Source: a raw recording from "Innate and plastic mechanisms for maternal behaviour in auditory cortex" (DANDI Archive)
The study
Mouse pups away from the nest emit ultrasonic distress calls, and virgin females can learn to retrieve them while co-housed with a mother and litter. The authors imaged calcium in excitatory or inhibitory auditory cortex neurons of female mice while playing pure tones, pup calls and tempo-morphed calls, to ask how much call sensitivity is innate and how experience and oxytocin shape it.

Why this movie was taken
It is one of many recordings across animals, stages and sounds, not chosen for what it shows. A co-housed virgin female (C57BL/6) was imaged in vivo by two-photon microscopy 24 h after first retrieving pups, while prototypical calls (the most common interval between syllables) were played; sound times are not stored. One grey panel shows a calcium indicator (name not recorded) in excitatory neurons; a cell brightens as calcium rises with firing. The clip lasts 59.14 s (232 frames, about 0.26 s apart), an excerpt of raw frames 699-932 of 1220. It has a 3-frame running mean (0.8 s), slight smoothing, fixed contrast and gamma 0.7; brief events are blurred in time. Motion and bleaching are uncorrected, the scale is not recorded, and the picture may be rotated or mirrored.

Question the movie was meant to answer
Do excitatory neurons change in calcium signal while prototypical calls are played at this stage, and if so which cells and when?

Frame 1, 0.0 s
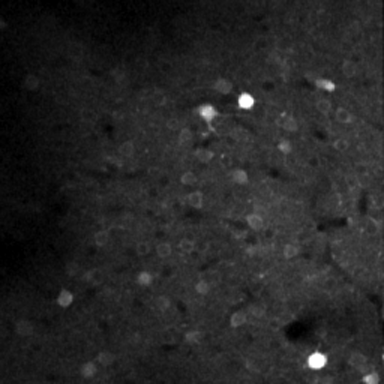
Excitatory neurons of the auditory cortex, probably in the superficial layers that two-photon imaging usually reaches, fill this plane of a living mouse's brain. Sound-driven input from thalamus and neighbouring cortex depolarises them; when they spike, voltage-gated channels admit calcium, the indicator brightens, and pumps and buffers then clear the calcium over a second or so. The experiment asks whether pup calls at their usual tempo recruit these cells one day after this virgin female first retrieved pups, a stage when call sensitivity may be changing through experience and oxytocin.

At this moment most neurons look quiet. Many somata are faint rings, because the indicator sits in the cytoplasm and is kept out of the nucleus, and they barely stand out from the surrounding neuropil of fine dendrites and axons. A few cells are far brighter and filled through the nucleus, and one of these shows its proximal processes. A single frame cannot separate firing from high resting calcium or heavy indicator expression; nuclear filling, common in overexpressing cells in other preparations, favours the latter. The dark gaps and elongated bars are probably blood vessels, which carry no indicator. Only changes from each cell's own baseline will reveal activity.

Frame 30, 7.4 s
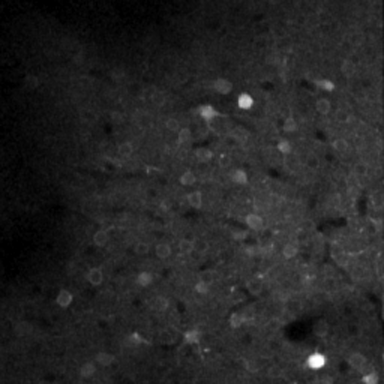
A few neurons change their calcium separately while most of the population stays near baseline, suggesting sparse firing rather than a volley across the field. Toward the lower left, one soma fades into the neuropil over about 5 s, then returns as a ring by 7.4 s, when a nearby ring-shaped neuron also appears. That late rise probably reflects new spiking in both cells. Near the lower edge, two other cells and their proximal processes become clearer from about 2.6 to 6.1 s, as expected if spikes also drive calcium into dendrites.

The brightest neurons dim together. The compact upper cell loses about a third of its signal, its branching neighbour and an elongated cell at the upper right about half, and the clipped lower cell only a little. Ordinary somata hold steady within a few per cent, so bleaching cannot explain this; calcium is probably clearing after firing that preceded the clip. At the upper right one ring cell fades while the ring cells beside it do not, which fits falling calcium better than a focal shift; tissue movement is limited to a brief, small jolt near 1.8 s. Without sound times, no change can be assigned to a call.

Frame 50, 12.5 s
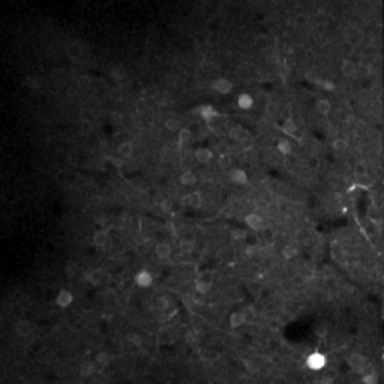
The clipped lower neuron fires first, and a set of thin neurites then switches on together, so calcium rises in processes across the field as well as in isolated somata. From 10.2 to 11.5 s the clipped neuron gains at least 40% and returns to the display limit, with processes visible around it by 11.8 s, as a burst that loads its dendrites would do. By 12.5 s fine segments stand out in the lower left and centre, one group radiating like a star from a dim centre, and much brighter branches curve around the vessels at the right, all barely visible at 11.8 s. Most somata stay near baseline, so these are probably dendrites, many of neurons lying just outside the plane, driven by shared input or back-propagating spikes; axons are possible. Vessels and cell outlines hold steady, and almost nothing is lost as the neurites appear, so a focal shift is a poor explanation. The filled lower-left soma more than doubles at the same time, probably by firing.

Before this, the ring-shaped neuron noted at 7.4 s peaks near 8.4 s with two processes visible, falls to about half by 9.4 s and fades more slowly until about 11 s, which supports a brief spiking event. The two lower cells lose signal over several seconds, and the compact upper neuron keeps dimming. The neurite event may follow a call, but spontaneous activity or movement-related arousal would fit too.

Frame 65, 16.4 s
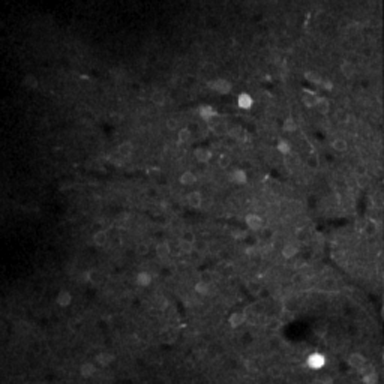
Calcium is clearing from the neurites that lit up at 12.5 s, while other processes become active in turn, so the field now shows staggered local events rather than one volley. The branches around the right-hand vessels fade mostly by 14.3 s. A short segment below the compact upper neuron, two curved segments beside a central vessel and two streaks at the upper left appear at about 13.8 s, peak near 14.3 s and have mostly faded by 15.9 s, dimming by half in about 1 to 1.5 s. New segments then appear near the upper right by 16.4 s. These are probably dendrites or axons of different neurons, many with somata outside the plane.

The compact upper neuron reverses its long dimming, roughly doubling between 15.1 and 15.9 s, probably from renewed spiking. In the lower left, firing passes between neighbours: the filled soma peaks at 12.8 s and declines, whereas the outer soma rises about fivefold from 12.3 s, peaks near 13.6 s and loses half its signal within about 1.5 s. The ring-shaped neuron that was active at 8.4 s rises again to peak near 14.1 s. Their different timing argues for separate firing, though none can be tied to a call.

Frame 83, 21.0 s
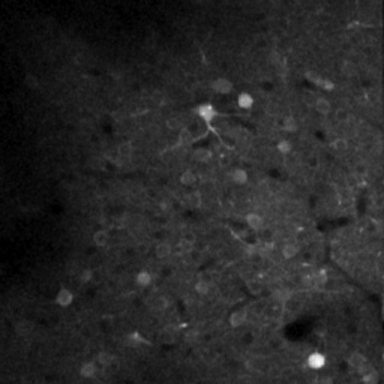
The field passes from a lull into a new round of activity, led by one neuron that fires strongly enough to load its dendrites with calcium. The segments active at 16.4 s largely fade by 17.9 s, and little replaces them until 19.5 s. The neuron just left of the bright upper cell then brightens through 20.2 and 21.0 s, and its branching dendrites stand out well beyond the soma. A build-up over more than a second suggests repeated spikes, probably back-propagating into those branches. Its primary dendrite was already faintly visible at 17.9 s, and its bright neighbour dims meanwhile, so a focal shift is unlikely to explain the whole rise.

Other elements join at staggered times: neurites by the right-hand vessels and a tapered lower-left process at 19.5 s, then a segment at the upper right edge at 20.2 s. The outer lower-left soma recovers by 21.0 s, while its filled neighbour barely changes. Loosely clustered onsets could reflect a call or spontaneous network drive.

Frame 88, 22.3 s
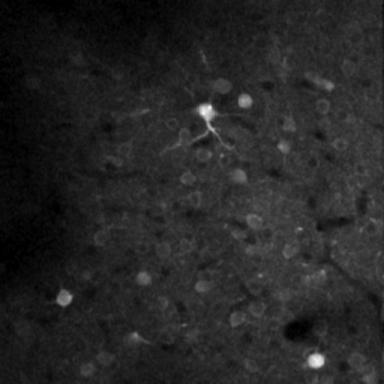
The branching upper neuron stays loaded with calcium, its soma brightening further by 22.3 s while its dendrites remain clear. Spiking has probably continued, since clearance alone would have begun to lower the signal. The outer lower-left soma more than doubles to a peak near 21.8 s, going from a ring to a bright, nearly filled cell, whereas its filled neighbour barely changes, which suggests separate firing.

Elsewhere calcium leaves some processes as another cell joins. The curved neurite beside the central vessel, bright at 21.0 s, fades and uncovers a soma outline that it had crossed, and a branched process above the large lower vessel also dims. A ring-shaped neuron appears left of that vessel by 21.8 to 22.0 s. The neurites near the right-hand vessels and at the upper right edge fade over the same period, as clearance would predict. Vessel edges and the surrounding somata hold their outlines, so these are probably separate small calcium transients rather than tissue moving through the focal plane.

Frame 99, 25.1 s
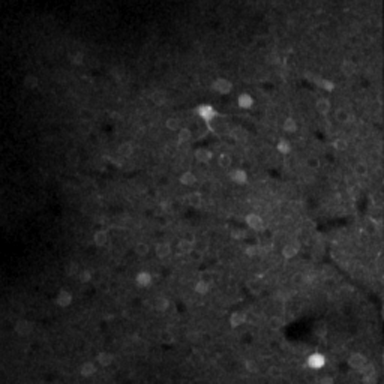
Calcium is now clearing from the neurons active at 21 to 22 s, and the field is returning toward baseline. In the branching upper neuron the forked dendrites lose half their signal about 1.5 s after their peak, whereas the soma takes about 3 s and stays well above the neuropil at 25.1 s. Thin dendrites, with more membrane per volume, typically clear calcium faster than somata, so this order suggests that strong spiking has stopped or slowed, though dim branches also vanish into background sooner. The outer lower-left soma falls from bright to a faint, nearly ring-like cell, while its filled neighbour holds and then rises slightly near 24.5 s, so their activity remains separate.

Short neurite segments above and around the large lower vessel appear at 22.8 s, are clearest near 23.3 s and are nearly gone by 24.1 s, a brief, probably dendritic event; one runs toward a dim soma above that vessel. A small soma just above the outer lower-left cell brightens at about the same moment. The ring neuron left of the large vessel fades, which completes a brief calcium transient.

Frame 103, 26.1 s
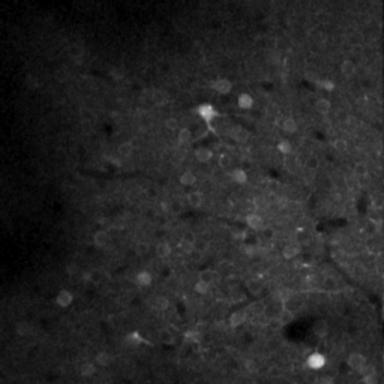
A new group of neurons and processes brightens together out of the lull, probably because calcium is rising in them. Near the lower edge, a cell with a tapered process and a neighbour with radiating processes go from barely detectable at 25.6 s to clear by 25.9 to 26.1 s; they are the pair noted at 7.4 s. A long, thin neurite and several bright puncta, probably dendrites or axons cut by the plane, emerge above the large lower vessel and to its right. Much the same set lit up at 19.5 s, so these elements may share an input.

Over the same frames the outer lower-left soma regains a little signal and the branching upper neuron's forked dendrites clear slightly while its soma changes little, so these cells join only weakly. Ordinary somata and vessel outlines stay put, and nothing comparable is lost as the group appears, which argues against a shift in depth as the main cause, though a very small one could help reveal thin processes. Most other somata hold or dim, arguing against a population-wide response; no call can be assigned.

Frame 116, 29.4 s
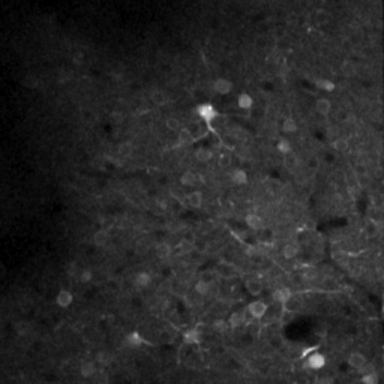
Two adjacent neurons toward the left fire briefly, and then several other neurons and many neurites brighten almost together by 29.4 s, the broadest recruitment since 12.5 s and one that now includes somata. The left-hand pair is absent at 26.1 s, emerges from 26.6 s, is brightest at about 27.1 to 27.4 s and declines over the next 2 s, as a short burst in neighbouring cells would. A small sideways jolt near 27.5 s cannot account for them. After a relative lull, a short, thick process beside the clipped lower cell lights up by 28.9 s. By 29.4 s the branching upper neuron brightens in both soma and forked dendrites, as expected from renewed spiking. The outer lower-left soma, which had faded to about 28.7 s, also returns, and a ring neuron with its own process rises from nothing left of the large vessel. Oblique neurites, probably dendrites, appear in the centre.

The long neurite noted at 26.1 s leads to a soma that becomes visible above the large vessel by 27.1 s, so it is probably that neuron's dendrite.

The neuropil brightens by about a tenth at 29.4 s, while many somata stay steady, so recruitment is selective. Gains far outnumber losses, so calcium probably explains most of it, with slight movement contributing at most. Shared input, perhaps a call, or spontaneous or arousal-related drive could explain it.

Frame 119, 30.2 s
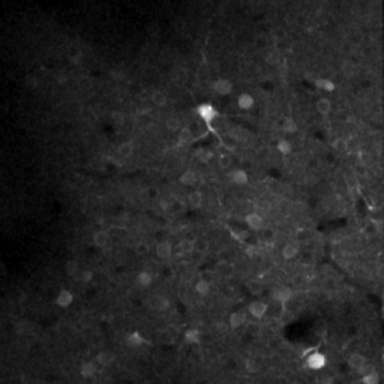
The cells recruited at 29.4 s begin to clear calcium at different times while the clipped lower neuron starts a new rise. The ring neuron left of the large vessel peaks at 29.7 s and has lost about 40% by 30.2 s. The long dendrite of the soma above that vessel and the radiating processes of the lower pair's right-hand cell fade within 0.8 s, faster than their somata, as thin processes that clear calcium quickly would. The oblique central neurites remain bright and fan out from a dim centre beside the central vessel, probably the dendrites of one neuron near the plane. The outer lower-left soma peaks only at about 30 s. Such staggered peaks and decays, with vessel edges steady, fit separate calcium transients better than a change of depth.

The clipped lower neuron gains about a quarter between 30.0 and 30.2 s, so it has probably begun to fire. The branching upper neuron keeps a bright soma and primary dendrite while its outer left branch dims, so its calcium remains high. Near the right-hand vessels a neurite brightens by 30.2 s, on a different branch from those that lit up at 12.5 and 19.5 s. No call can be assigned.

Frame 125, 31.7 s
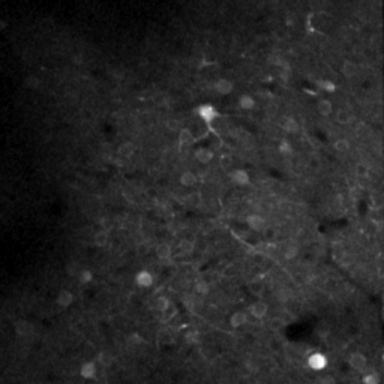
Several lower neurons fire in succession while those recruited at 29.4 s clear their calcium. The clipped neuron climbs until 30.7 s, to about 70% above its level at 30.0 s, and its thin processes show for about a second, as back-propagating spikes would produce. The soma at the lower-left edge more than doubles by 31.5 s. The filled lower-left soma is nearly steady until 31.5 s, then doubles by 31.7 s and is still rising. With it, long dendrites fan out again from the dim centre beside the central vessel, and a star-shaped set of neurites appears in the lower centre, much as it did with this same soma at 12.5 s. The repeat suggests that these neurons share an input.

Neurites also emerge at the upper right and beside upper vessels. The soma above the large vessel, the tapered lower cell and the short process beside the clipped cell fade, and the ring neuron left of the vessel falls to about a quarter of its peak before steadying. A sideways jolt begins at about 31.5 s, but steady somata lose less than a tenth of their contrast, so movement probably contributes little. The branching upper neuron dims only modestly, so its calcium remains elevated.

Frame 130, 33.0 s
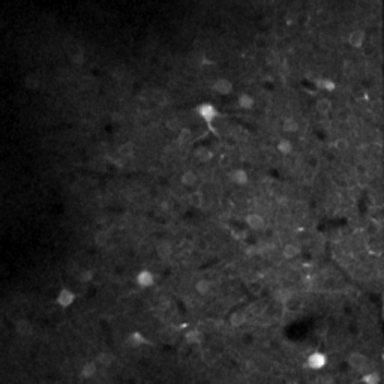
The filled lower-left neuron completes a strong, short burst as its outer neighbour begins to fire. The filled soma peaks at 32.3 s at about four times its level at 31.5 s, and has already lost over a third of that by 33.0 s, so spiking has probably stopped and calcium is clearing. Another small cell just beyond it rises and falls between about 31.5 and 33.0 s, and the lower-left edge soma clears. The outer soma is faint until 32.3 s, then brightens through 32.5 and 32.8 s into a strong, angular cell body by 33.0 s.

The tapered lower cell returns over the same frames, as do puncta and thin, straight processes above the large vessel. This group also brightened at 26.1 s, so it may share an input with the outer neuron. The long neurite beside the central vessel and the upper-right branches meanwhile fade, a lower-central neurite is clearest at 32.0 to 32.3 s and is then lost, and a ring-shaped neuron appears at the upper right. Ordinary somata keep their outlines, so one set of neurons is probably clearing calcium as another is recruited, with only a small jolt near 32 s.

The branching upper neuron's soma dims only a little while its forked dendrites fade, as faster dendritic clearance would predict. Most somata stay near baseline.

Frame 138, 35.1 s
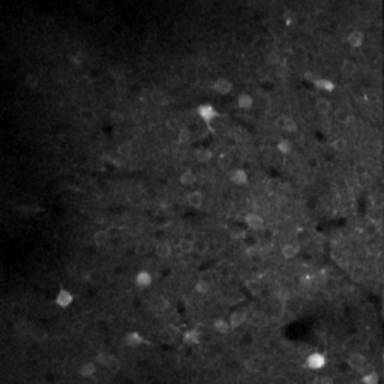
The field reaches its broadest activity so far near 33.5 s, when puncta and thin processes across the right half brighten together and the neuropil rises about 20% above its level at 31 s. Many axons and dendrites have probably been driven at once, although few somata take part. The ring-shaped neuron at the upper right peaks at 33.5 s and loses about half by 35.1 s. A filled soma in the upper centre, until now flat, gains about half again by 34.3 s and is nearly back to baseline by 35.1 s, a short transient. The radiating processes of the lower pair's right-hand cell are clearest at 33.8 s, a rounded soma appears beside the cells left of the large vessel by about 34 s, and short neurite segments light up at the left at 33.8 to 34.3 s.

The outer lower-left neuron is probably still firing. It peaks at 33.8 s, becomes more filled and loses little more than a tenth by 35.1 s, whereas after its peaks at 13.6 and 21.8 s it lost half within about 2 s. The filled neighbour eases slowly, and the tapered cell, the puncta and the straight processes dim sooner. The branching upper neuron keeps a bright soma while its fork fades, as dendritic clearance would predict. Slight movement may add to the peak, but the steady somata change little. Shared input from a call, spontaneous drive or arousal could all explain it.

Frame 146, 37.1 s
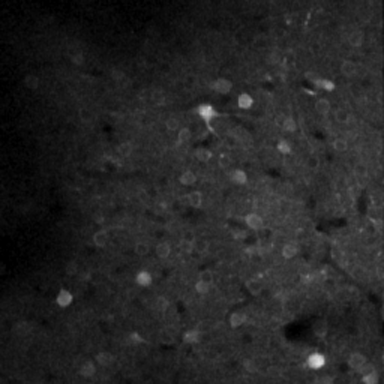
The compact neuron just right of the branching upper cell is probably firing, the clearest candidate for new activity here. Its soma brightens by 35.8 s, holds roughly level, then steps up at 37.1 s, while the oval soma above it barely changes. A stepped rise limited to one of these neighbours fits renewed spiking better than refocusing.

At the upper right a set of neurites becomes active as the earlier group clears. A short, bright process beside the upper-right vessel emerges from 36.1 s, and a long, thin neurite and beaded branches are clear by 36.9 s, partly on the same lines as the neurites that lit up at 31.7 s. Vessel and soma outlines around them do not change, so the same fibres have probably been driven again. The tapered lower cell, the rounded soma left of the large vessel and the ring neuron at the upper right fade gradually, as clearing calcium would. The branching neuron's fork lengthens slightly without its soma brightening; a little dendritic calcium or a small movement could explain that.

The outer lower-left neuron loses its visible process and dims by about a quarter, so its spiking has probably slowed. No population-wide response appears.

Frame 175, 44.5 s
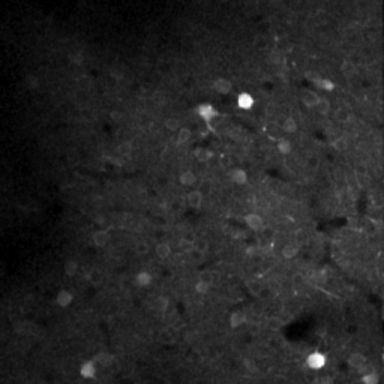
The compact upper neuron fires in repeated bursts, and a cluster of other cells becomes active around 42 to 43 s. The compact cell, the same bright neuron followed since the start, peaks at 38.4 s, sags at 39.7 s, peaks higher at 41.0 s, falls to half by 43.0 s and is high again at 44.5 s. This fits successive bursts with partial calcium clearance between them; its rises far exceed any change in the steady cells near it.

In the cluster, dendrites first fan out from the dim centre beside the central vessel at 42.0 s, as they did at 30 and 31.7 s. The soma near the lower-left edge, faint until 42.0 s, then rises about fivefold by 43.3 s with long, branching dendrites, while the cell touching it stays faint; back-propagating spikes fit best, and it dims afterwards. Over the same second the clipped lower neuron gains nearly half, and the outer lower-left neuron, dim since about 41 s, more than doubles briefly. Such close timing suggests shared drive. Movement near 42.8 s lowers the contrast of steady somata by only about 8%, too little to explain these rises.

Neurites also appear at the right-hand vessels at 41.0 s, beside the upper-right vessel at 42.0 s and elsewhere at 44.5 s, probably as local activity. Recruitment stays sparse, and no rise can be tied to a call.

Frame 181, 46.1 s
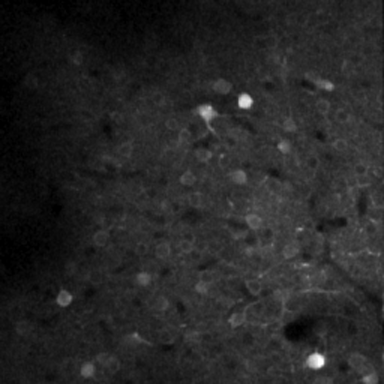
A neuron above the large lower vessel lights up with its dendrites, together with the outer lower-left neuron and neurites at the right, probably as a shared round of spiking. A short process near the right-hand vessels appears at 45.6 s, followed by beaded segments beside them. By 45.8 to 46.1 s long branches arch around the large vessel and converge on the soma above it, the one whose long dendrite was traced at 27.1 s, so they are probably its dendrites filling with calcium. The outer lower-left neuron fades until 45.6 s, then more than triples by 46.1 s, and the tapered lower cell appears near it.

These elements also became active together around 19.5 to 21, 26 and 33 s. Steady somata and vessel outlines do not change as they appear, and very little is lost, so recurring shared input explains the repeat better than a return to the same depth.

Puncta beside an upper-right soma fade early in the interval. The lower-left edge soma dims throughout, consistent with calcium clearing after its burst, and the compact upper neuron loses nearly a third from its peak at 44.5 s. Most somata stay near baseline, and no rise can be assigned to a call.

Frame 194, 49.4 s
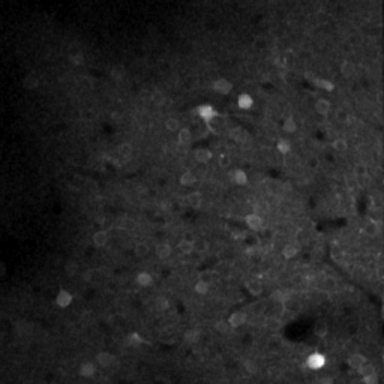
The round of activity at 46.1 s passes to other neurons and then clears. The outer lower-left soma peaks at 46.3 s. The clipped lower neuron gains about a fifth and the branching upper neuron about a quarter by 46.9 s, probably from further spikes, and both then decline. The segments beside the right-hand vessels fade through 46.6 and 47.1 s, while the long branches arching over the large lower vessel persist faintly to about 47.6 s.

A smaller second round follows: the outer lower-left soma, down to half by 47.6 s, rises again to 48.6 s, as the tapered lower cell and some of the same right-hand segments brighten near 48.4 s. Most of these are dim again by 49.4 s. Because the same elements rise together twice within 3 s while steady somata hold, repeated drive fits better than movement in depth.

The compact upper neuron loses signal gradually, a slow decline that fits clearance after its earlier bursts. A soma right of centre gains a thin process, probably a dendrite, by 48.4 to 49.4 s without comparable somatic brightening, which could be local dendritic calcium or slight refocusing. Most somata stay near baseline.

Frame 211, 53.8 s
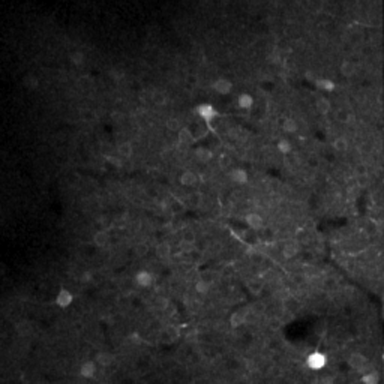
The field goes from sparse, staggered signals to a widespread, nearly synchronous brightening of neurites, probably mostly from calcium entry. The clipped lower neuron acts first: it gains about a third between 50.2 and 51.2 s and returns to the display limit, while thin processes radiate from it by 50.9 to 51.7 s. This is its latest in a series of steps, after those at 10.5, 30.2, 42.5 and 46.5 s, and fits spiking that loads its dendrites. Neurites beside the right-hand vessels then peak near 52.2 s and largely fade by 53.0 s while the central somata hold steady. They trace the same branches that lit up at 12.5 s, so one dendritic or axonal arbor has probably been active twice.

Between 53.0 and 53.8 s, segments appear from the lower left to the upper right edge. The outer lower-left soma returns after fading almost completely, now with fine processes, and the branching upper neuron brightens along its fork. The dendrites around the dim centre beside the central vessel fan out as they did at 31.7 and 42.0 s, crossing a soma outline there. Vessels and most somata keep their outlines, so shared drive explains this better than a depth shift. The compact upper neuron keeps dimming, so recruitment of somata remains selective, and no call can be assigned.

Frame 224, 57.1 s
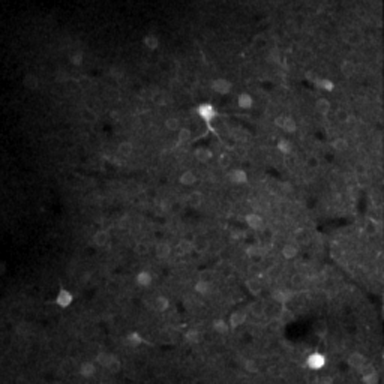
One lower-left excitatory neuron gives one of the clearest transients of this clip, fitting a short spike burst followed by calcium clearance. It lies just beyond the filled soma, barely visible at 53.8 s. It emerges at 54.3 s, is bright with a downward process, probably a dendrite, by 54.8 s, then loses more than half by 55.8 s. Its faint body remains in view at 57.1 s, so the cell loses signal without leaving the plane. The filled soma peaks earlier, at 54.3 s, and declines, and the star-shaped neurites of the lower centre light up with them. The same soma, neurites and small cell brightened together near 32 s, so this group probably shares an input. Neurites beside the right-hand vessels are bright at 54.3 to 54.8 s and mostly gone by 55.3 s, as the neuropil peaks near 54.3 s.

Other neurons follow their own courses. The long central dendrites clear, the tapered lower cell stays bright, and the soma above the large vessel brightens with its dendrites by about 56.5 s. The outer lower-left neuron holds near its peak for almost 3 s and the branching upper neuron peaks near 55.5 s, so both are probably still firing. At the top edge of the tissue a rounded soma, invisible until 56.6 s, rises by 57.1 s. Most other somata barely change, so recruitment remains sparse, with no call assignable.

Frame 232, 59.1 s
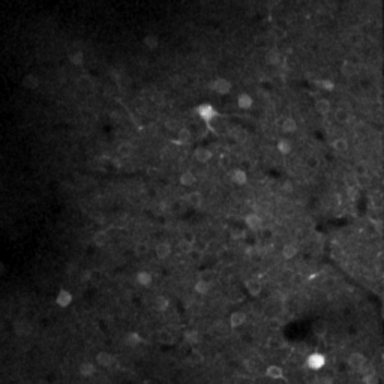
A ring-shaped neuron near the lower edge, beside the clipped cell, probably begins to fire as the clip ends. Nearly invisible at 58.4 s, it appears by 58.9 s and is bright with fine processes by 59.1 s, its nucleus still dark, as a calcium rise in cytoplasm would look. No decay phase follows, so spiking cannot be confirmed. The rounded soma near the top does show one: it peaks at about 57.5 s and has lost more than half its rise by 59.1 s, completing a short transient.

Short, bright neurites also appear by 58.9 s, up and right of the large vessel and left of the branching neuron, the latter extending into a long, thin process by 59.1 s. Local calcium entry is the likeliest cause, since steady somata and vessels do not change with them. The tapered lower cell and the soma above the vessel fade, and the outer lower-left soma dims from 58.4 s after holding its peak since 54 s, all as calcium clears. The branching neuron's fork shortens while its soma dims more slowly, the order seen after 22 s.

Most somata hold steady, so the clip ends with sparse, staggered activity. Whether calls drove it cannot be judged without sound times.

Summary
Excitatory auditory cortex neurons admit calcium through voltage-gated channels when they spike; the indicator brightens, then dims as pumps and buffers clear the calcium. Here they were sparsely active, in staggered bursts and a few shared rounds. The compact upper neuron began very bright, declined over about 15 s, doubled near 15.5 s, then peaked at 38.4, 41.0 and 44.5 s before dimming. Its branching neighbour rose from 19.5 to 22.3 s and again near 30 and 55 s; its dendrites faded in about half the time its soma took. The clipped lower neuron stepped up near 10.5, 30.5, 42.5, 46.5 and 50.5 s. The filled lower-left soma burst at 12.8, 32.3 and 54.3 s, and the outer one repeatedly. Briefer transients came from a ring neuron at 8.4 s, an adjacent pair at 27.1 s, one left of the large vessel at 29.7 s, cells in the upper right and upper centre at 33.5 and 34.3 s, an edge cell at 43.3 s, a lower-left cell at 54.8 s and one near the top at 57.4 s. Neurites and neuropil brightened broadly near 29.5, 33.5 and 54 s; neurites alone did so at 12.5 s. Most somata stayed steady. Their constant signal rules out strong bleaching, and with stable vessels and few matching losses it makes depth shifts an unlikely cause of most events. Small jolts occurred near 1.8, 27.5, 31.7 and 42.8 s, and slight refocusing could still affect the thinnest processes.

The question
The movie answers this partly. Some excitatory neurons do change calcium during the recording. The compact, branching, clipped and two lower-left neurons are the strongest repeated cases, followed by the single transients at 8.4, 27.1, 29.7, 33.5, 34.3, 43.3, 54.8 and 57.4 s. No widespread somatic response appears, although neuropil rose by up to about 20% near 33.5 s. In awake rats too, sounds strongly drive fewer than 5% of auditory cortex neurons at any instant (PMC2214813). Whether calls caused any rise cannot be judged: sound times are missing, and timing is blurred by the running mean. Nor can one animal at one stage show an effect of retrieval experience or oxytocin.

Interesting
1. Some groups of neurons and neurites brighten together again and again. One includes the tapered lower cell, the soma above the large vessel and scattered puncta (19.5, 26.1, 33.2, 45.9 and 54.3 s); another includes the filled soma and star-shaped neurites (12.5, 32 and 54 s). Shared input from calls, spontaneous drive or arousal could recruit them. Confidence is moderate that the groups recur, low for the cause. Aligning onsets to sound and pupil records would test it. By contrast, the compact and branching upper neurons are not reliably opposed: they fell together during the first 15 s, diverged later, and were uncorrelated in another recording of the same cells.

2. Neurites beside the right-hand vessels light up repeatedly, but not as one arbor. The same branches are active at 12.5 and 52.2 s and partly at 41.0 s; another set is active at 19.5 and 54.3 s, and a third at 30.2 and 42.2 s. They probably belong to at least three neurons. Confidence is moderate to high that these are real events. Fast volumetric imaging with a calcium-insensitive second label would trace each to its soma.

3. The compact neuron has a filled nucleus, a mark of excess indicator that has been linked to weaker responsiveness (PMC9699699), yet its signal changes several-fold and falls over many seconds, as does that of the clipped neuron. They may fire for long periods, or excess indicator may slow calcium clearance. Confidence is moderate for the slow kinetics, low for the cause. Simultaneous cell-attached recording would distinguish these.

